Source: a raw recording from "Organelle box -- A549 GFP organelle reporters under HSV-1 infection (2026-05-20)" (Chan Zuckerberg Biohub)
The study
Live A549 human lung adenocarcinoma cells, each well carrying one GFP-tagged organelle marker, were left uninfected or given mCherry-tagged herpes simplex virus 1 (HSV-1) at MOI 3 and imaged by spinning-disk confocal.

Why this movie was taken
It is one of 16 infected fields in well C3 with the COG8 marker; 9 uninfected fields (well D3) are the control. The collection follows several organelles during infection; nobody chose this field for what it shows. Four panels of one field: top left, GFP-COG8 (Golgi marker), maximum projection that may miss part of the cells' depth; top right, label-free phase, one plane; bottom left, viral mCherry, which reports infected cells, one plane; bottom right, Hoechst (DNA), one plane. Eight frames at 0, 3, 6, 9, 12, 15, 18 and 21 h after virus addition; cells can move, divide or detach unseen between frames. 0.349 µm per pixel (each panel about 209 µm wide). Fluorescence has fixed contrast and gamma 0.7, so the brightest parts can saturate; bleaching, drift and focus are uncorrected. Fields of one well may overlap and are not independent replicates.

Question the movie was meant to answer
Do the COG8-GFP signal, cell shape, nuclear DNA stain and viral mCherry change over 21 h after virus addition, and if so when and in which cells?

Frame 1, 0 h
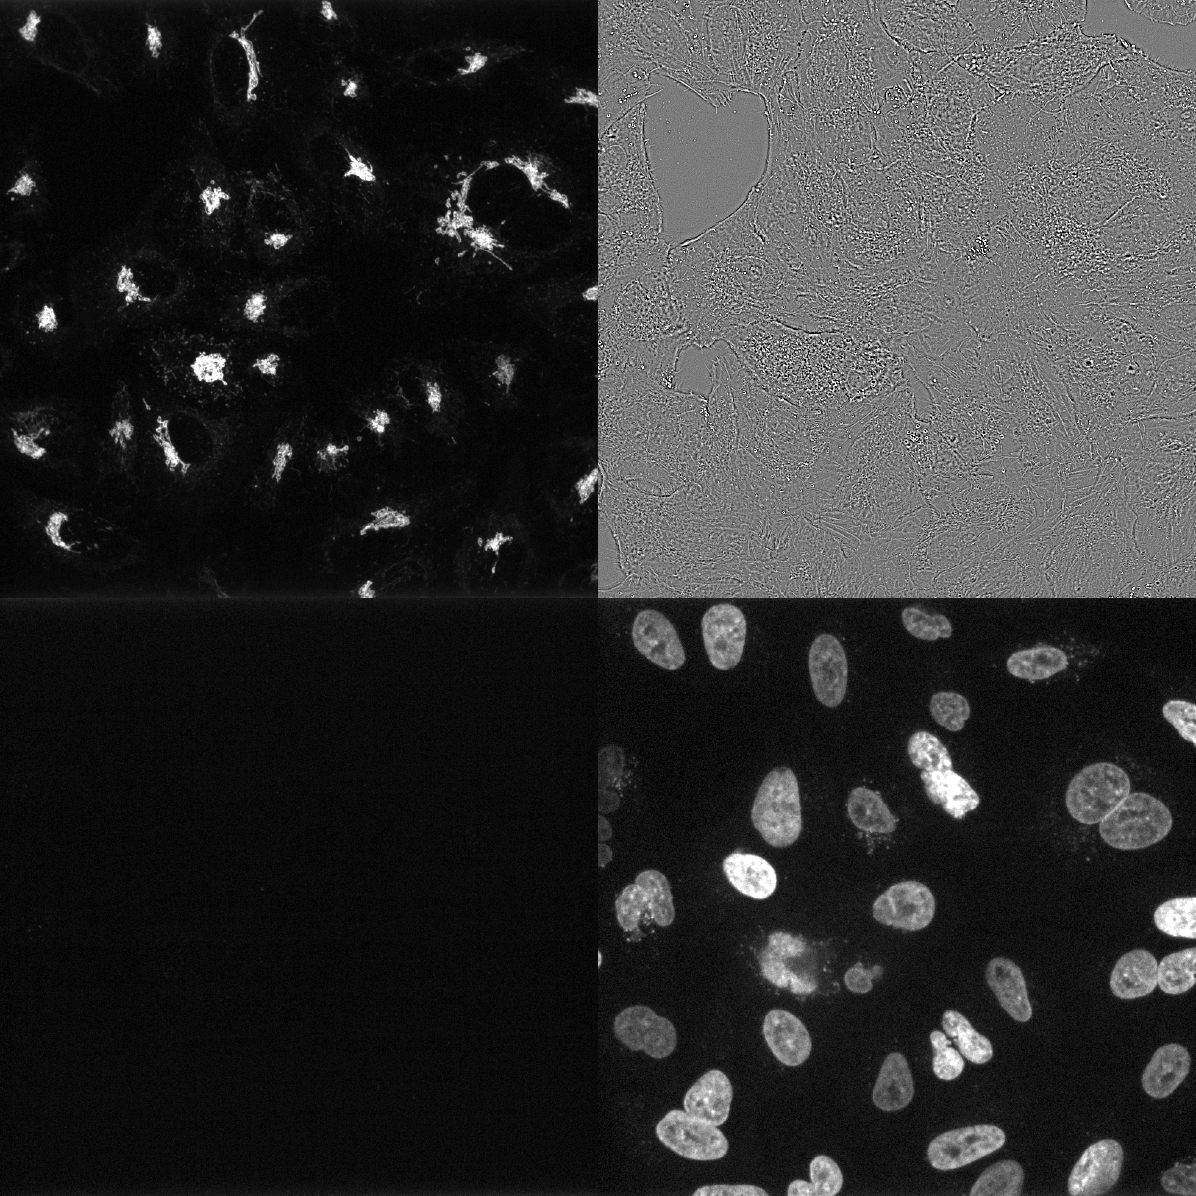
These A549 lung epithelial cells are at the start of infection, with their secretory machinery still in its normal layout. COG8 is a subunit of the COG complex, which tethers vesicles that recycle enzymes between Golgi cisternae, so COG8-GFP marks the Golgi. In most cells it forms one compact, ribbon-like cluster against the nucleus, where microtubules and dynein normally gather Golgi stacks. A very large cell, apparently binucleate, instead spreads its Golgi in an arc around its two touching nuclei, with loose fragments at one end.

From other work, HSV-1 capsids travel along microtubules to nuclear pores, the viral DNA replicates in the nucleus, and new capsids acquire their final envelope from trans-Golgi and endosomal membranes. The experiment therefore asks whether infection reorganises the Golgi, nucleus and cell shape, and in which cells.

No cell shows viral mCherry yet, as expected before viral genes are expressed; this cannot tell us which cells have taken up virus. The cells lie flat in a nearly confluent sheet with a few open gaps. Most nuclei are smooth ovals with textured chromatin, but several are lobed or paired, and a few cells have irregular nuclei or Hoechst-positive specks in the cytoplasm. This variation precedes any viral effect and should not later be credited to infection.

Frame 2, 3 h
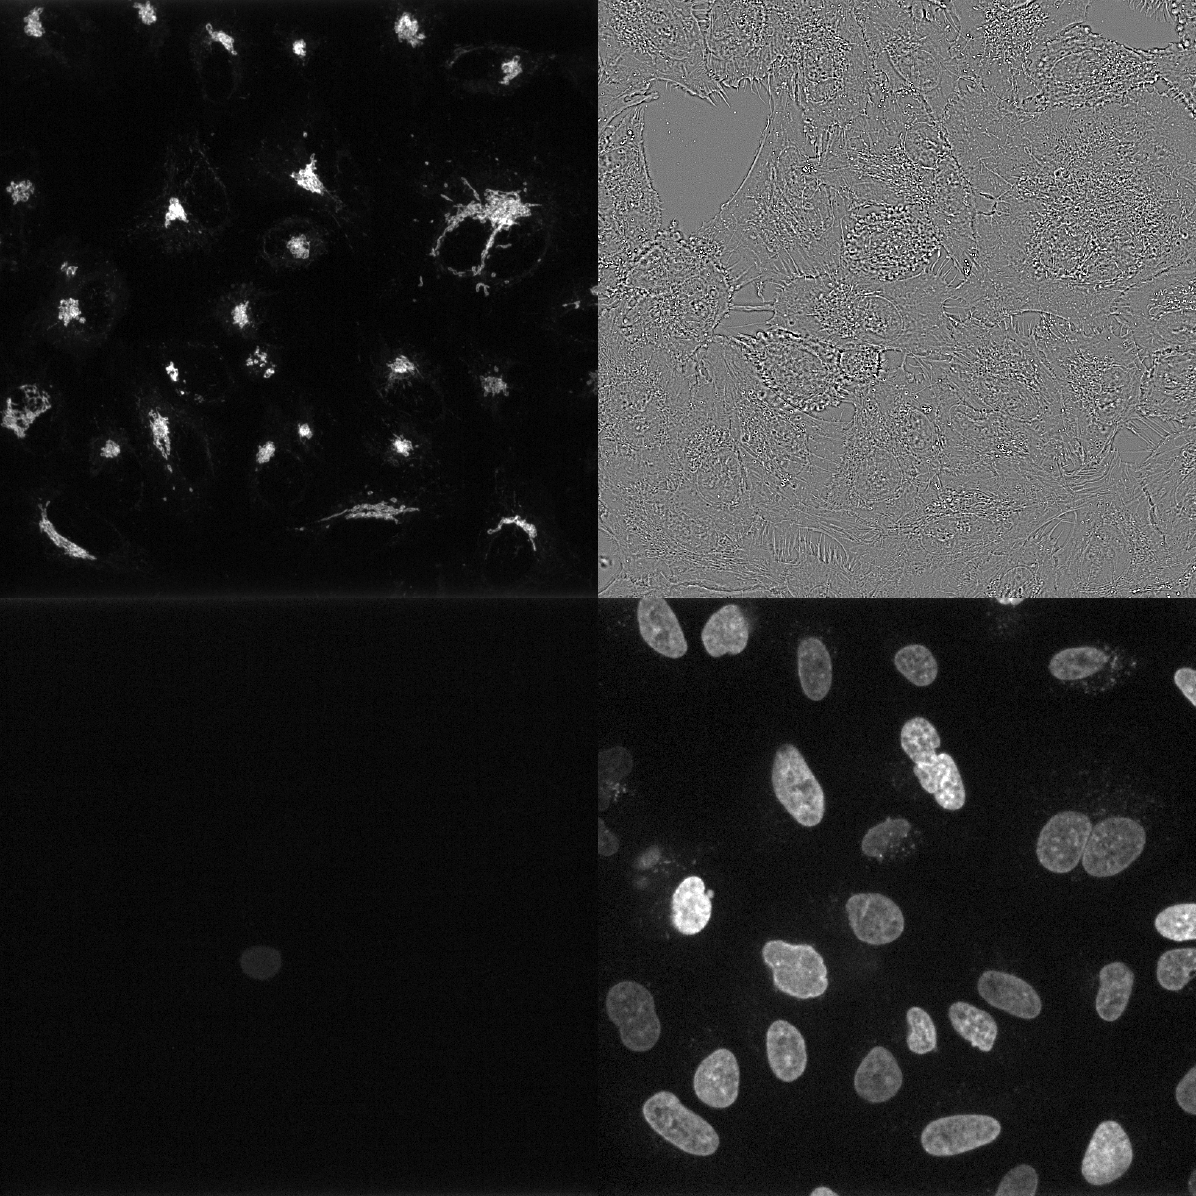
The first viral mCherry appears, faintly and in a single cell: the small one beside the large granular cell. It fills a smooth oval about as wide as the rounded cell body. Early viral gene expression could explain this, but one dim signal could also be autofluorescence from an unhealthy cell. Its COG8 has gone from a compact cluster to separate puncta, and its small, lobed nucleus is no longer visible in the Hoechst plane, perhaps lifted out of focus by rounding.

The large neighbour has retracted, with a beaded edge, a smaller Golgi and a lobed nucleus with a bright rim. Another granular cell has also drawn in, around a compact Golgi. Neither shows mCherry, so infection cannot be blamed yet.

Elsewhere the sheet looks healthy and motile: cells close the small gap, and several touching nuclei separate, so these belonged to neighbouring cells. The binucleate cell's nuclei turn side by side and its Golgi gathers above them, sending a strand along their junction. That is probably ordinary microtubule-based repositioning.

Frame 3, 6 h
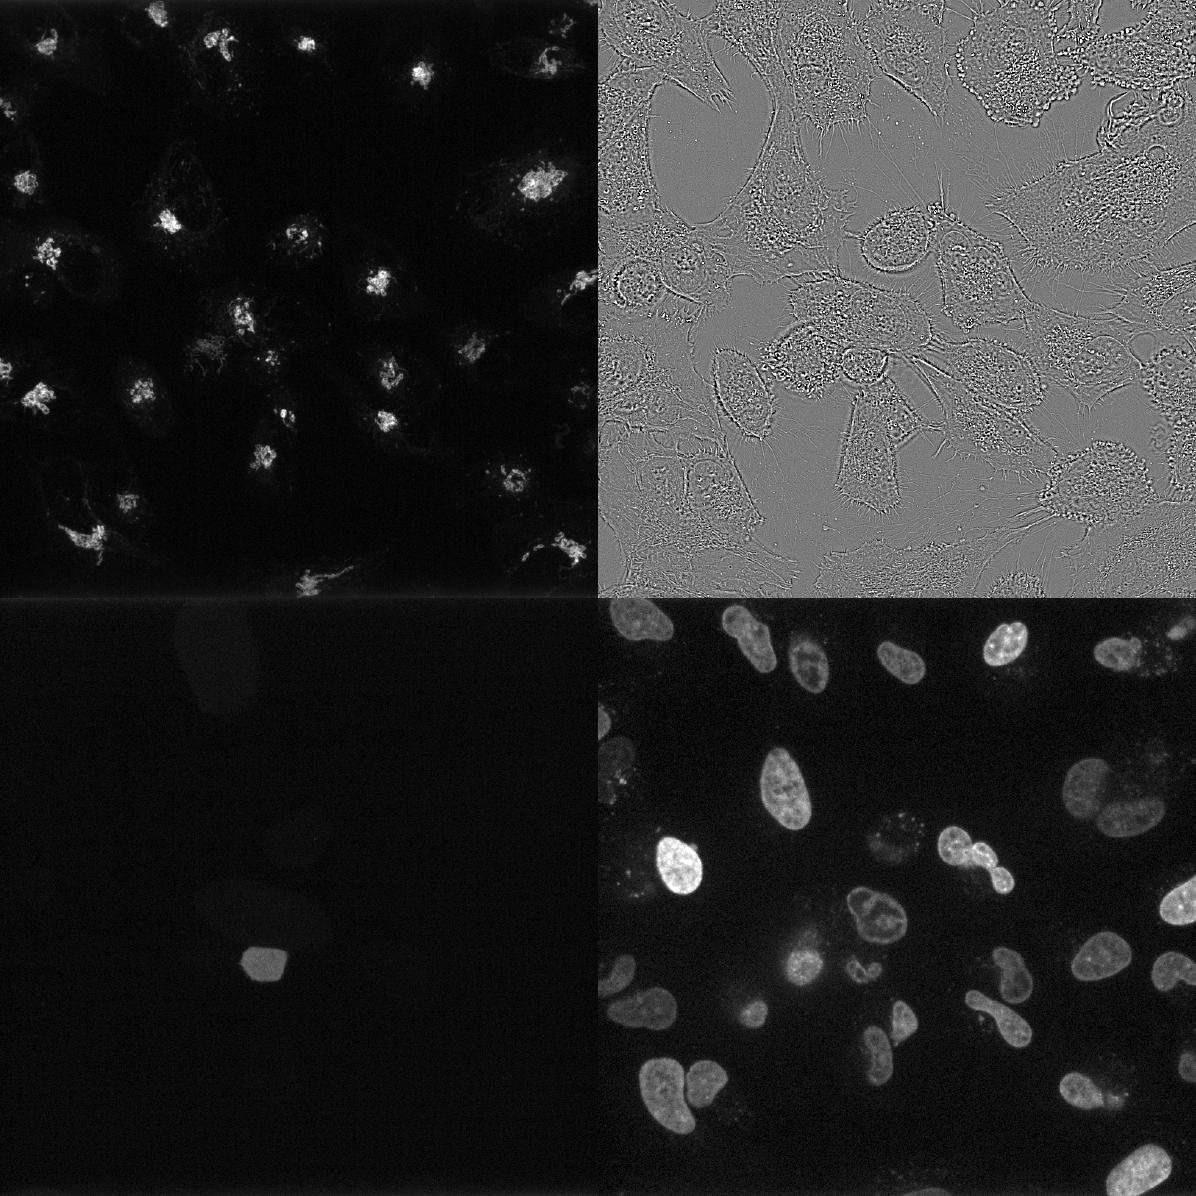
Infection is now established in several cells, and their nuclei show it. The small cell's mCherry has brightened strongly, so viral expression now explains its 3 h signal far better than autofluorescence. At least five more cells are faintly positive, and the giant binucleate cell is at the limit of detection. In two of the positive cells, chromatin that was evenly textured at 3 h is now pushed to the rim and into strands around dark areas. The small cell's nucleus is back in view, shrunken, lobed and similarly hollow. This fits viral replication compartments, which displace host chromatin in HSV-1 infection (PMC5473834), though no viral DNA is labelled here.

The sheet has also pulled apart: cells retract, leaving thin fibres, and cell-free area rises from about 3% to 15%, while gaps in uninfected wells close over the same hours. Retraction therefore belongs to the infected well, although it includes cells with no detectable mCherry, which may be infected below detection or responding to neighbours.

Golgi changes are mixed. COG8 has opened into separate pieces in the first positive cell, is loosening in several faintly positive ones, and is also broken up in an oval cell with no mCherry yet, so loosening can precede a detectable reporter. The giant cell's Golgi has instead gathered into one cluster, probably as the cell contracts.

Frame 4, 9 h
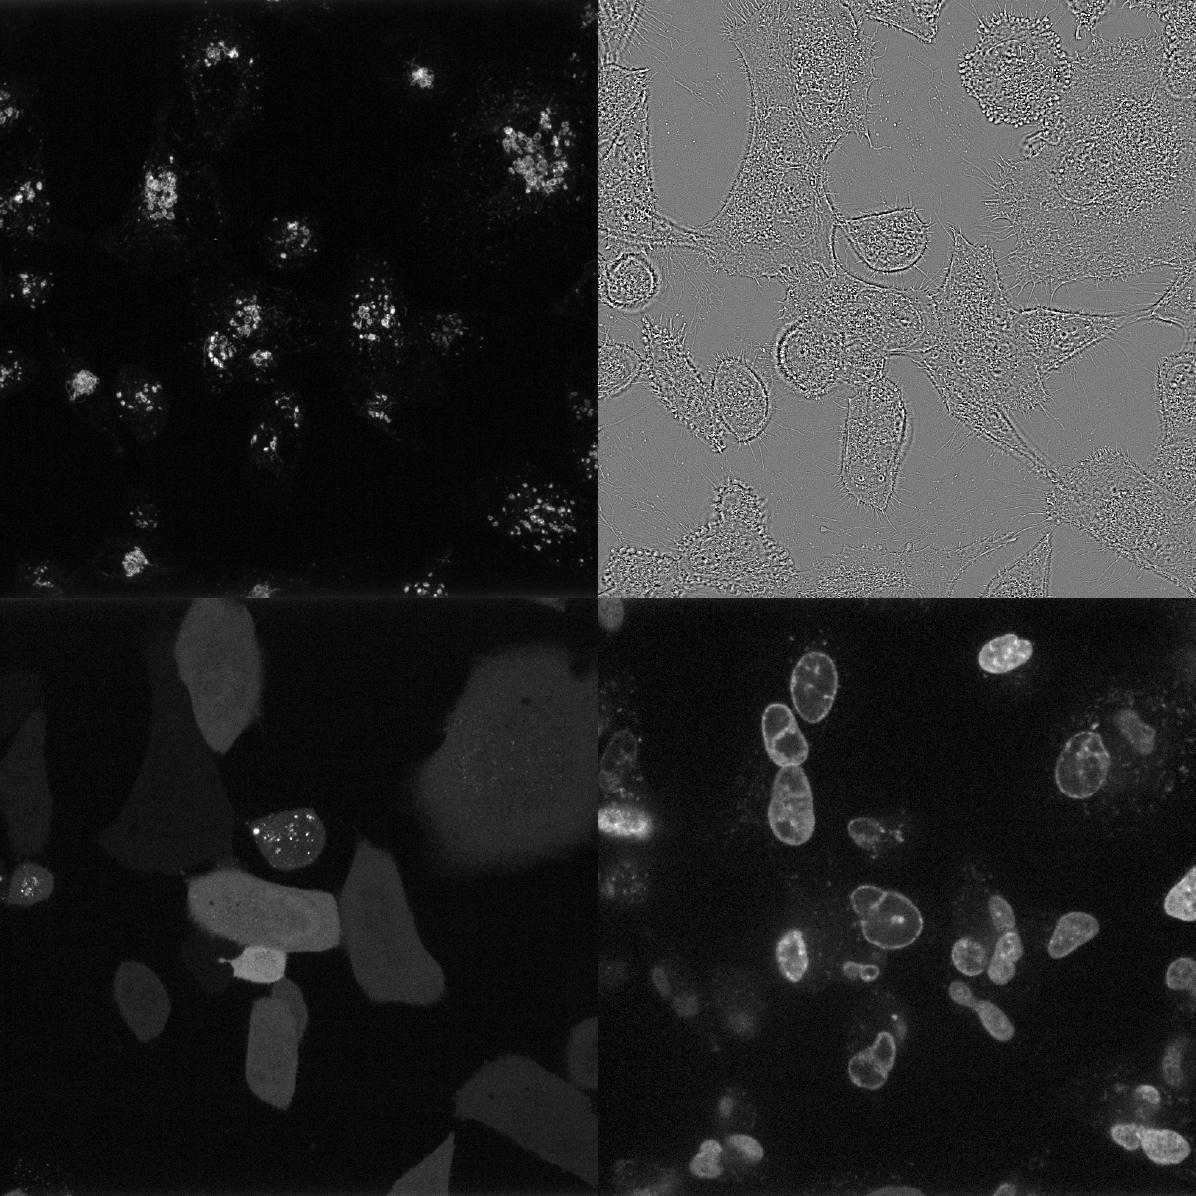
Infection has spread from a few detectable cells to more than ten, and in these cells the Golgi is coming apart. In the binucleate cell, now clearly mCherry-positive, the single COG8 cluster of 6 h has opened into a looser group of rounded pieces, many of them hollow rings about 2 to 3 µm across, so Golgi membranes are probably swelling as the ribbon breaks up. Other positive cells show similar pieces. Several mCherry-negative cells, including the granular one with bright, textured chromatin, keep a compact Golgi, as do uninfected wells, which ties the dispersal to infection. HSV-1 is known to fragment and disperse the Golgi in epithelial cells and to dilate its cisternae in neurons (PMC5572415), though COG8 alone cannot show whether all Golgi membranes have broken up.

Chromatin clearing has advanced: the elongated positive cell's nucleus is now a thin rim with a dividing strand and one bright spot, and several others are hollow, as expected if replication compartments enlarge. The uppermost cell's nucleus has also grown, from about 240 to 370 µm² in section. Some positive cells with scattered COG8 still have solid nuclei, so the two changes are not strictly coupled.

Two rounded cells also contain bright mCherry puncta, perhaps viral assemblies or lysosomes. Cell-free area reaches about 25%; retraction includes mCherry-negative cells, so it does not identify which cells express virus.

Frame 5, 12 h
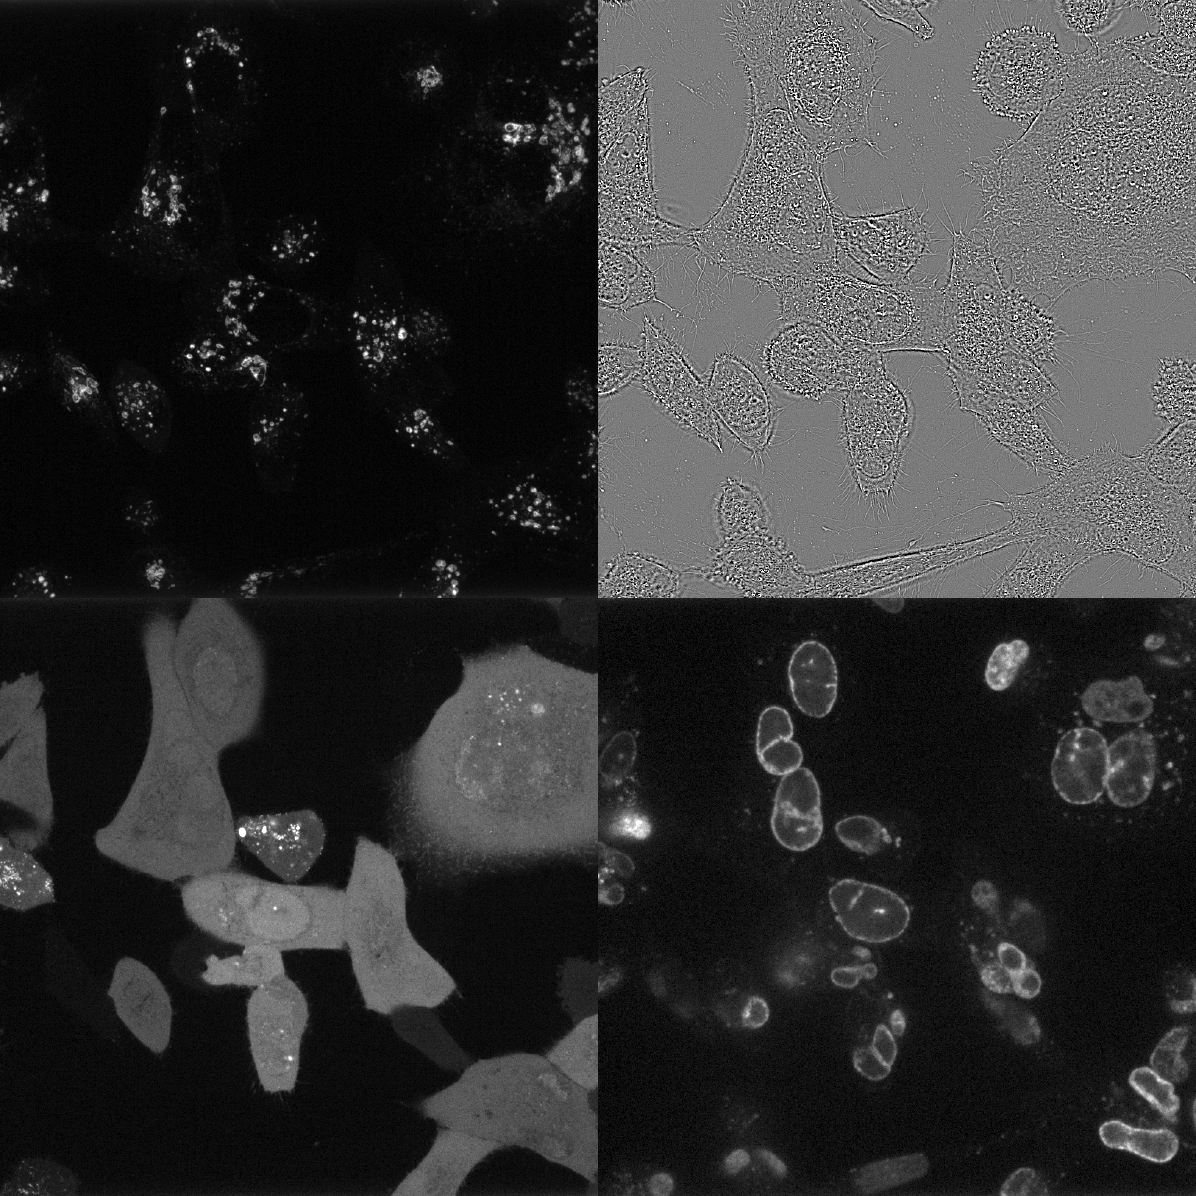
Infection moves into a late, high-expression phase: mCherry rises sharply in nearly all positive cells, and its distribution changes. In the elongated cell it is now slightly brighter in the nucleus than around it, with one intense spot, and puncta lie beside the nucleus near the fragmented COG8. The fine puncta around the giant cell's nuclei become clearer, and in the small punctate cell the bright bodies persist in similar number. If the tag is on a virion protein, this fits nuclear assembly followed by cytoplasmic envelopment, though the puncta could be lysosomes or protein aggregates.

Both nuclei of the giant cell are now largely cleared, with strands and bright rims. Beside them a third, diffuse Hoechst-positive body has a hole filled by an mCherry patch of about 13 µm², consistent with a viral compartment excluding host DNA. Lower-right nuclei that were solid at 9 h have become bright rims, so the earlier mismatch may simply mean that Golgi scattering can precede visible chromatin clearing. COG8 fragments now curve around the elongated cell's nucleus and that of the uppermost positive cell.

The granular cell, with mCherry barely above background, still keeps textured chromatin and a compact, slightly loosened Golgi. Most infected cells remain attached and spread, so these internal changes do not require detachment.

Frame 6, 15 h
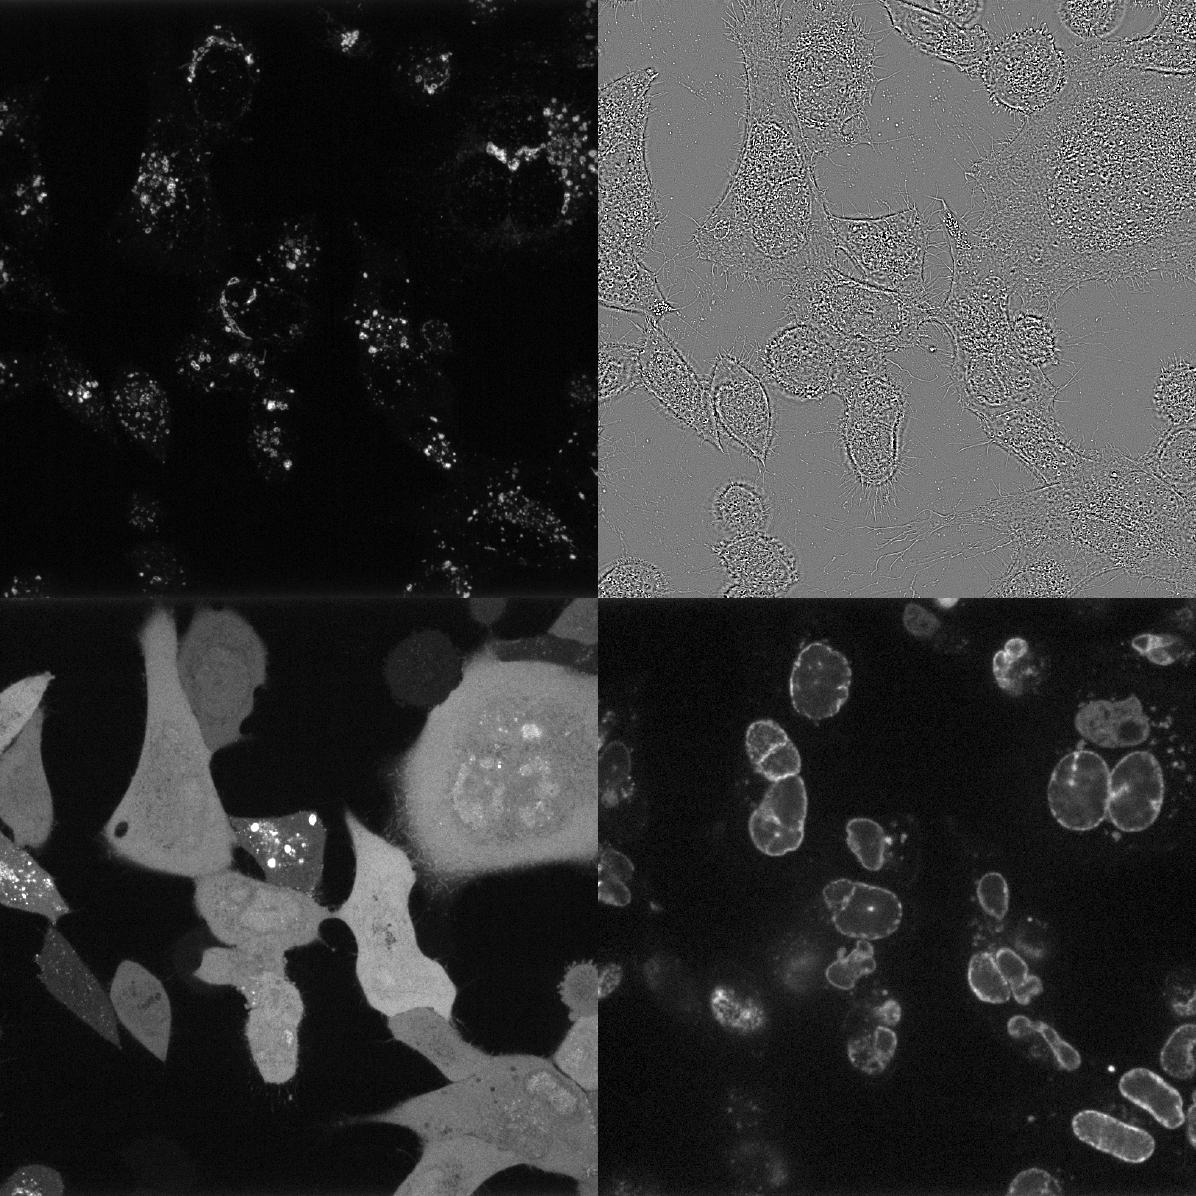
Late-phase infection is now reaching cells that had lagged. The granular cell next to the giant cell, until now the comparison cell, turns faintly but clearly positive. Over the same interval its compact COG8 cluster opens into scattered pieces and its chromatin breaks into rounded, lobed bodies. A cell near the bottom edge repeats the Golgi change: its compact COG8 scatters as its first faint mCherry appears. Both strengthen the link to infection. A spindle-shaped cell, barely positive before, becomes clearly so and holds small mCherry puncta. Slow expression or later spread could explain the delay; HSV-1 onset is known to vary by more than 3 h between cells (PMC5671993).

In cells infected earlier, the Golgi is changing again. COG8 in the elongated cell shifts from coarse puncta to thin curves along the nucleus, and the uppermost cell's fragments join into longer arcs, perhaps because membranes follow rearranged microtubules. The uppermost nucleus now measures about 500 µm² in section, twice its 6 h value, as expected of expanding replication compartments. The giant cell's nuclei gain small mCherry patches, and the patch in its third Hoechst body doubles to about 26 µm².

The small punctate cell's mCherry bodies look fewer and larger, so fusion or aggregation is plausible. The elongated cell's intense mCherry spot has gone while its Hoechst spot remains in plane, so the focus itself has probably not changed. This cell also contracts, leaving a narrow bridge to its neighbour.

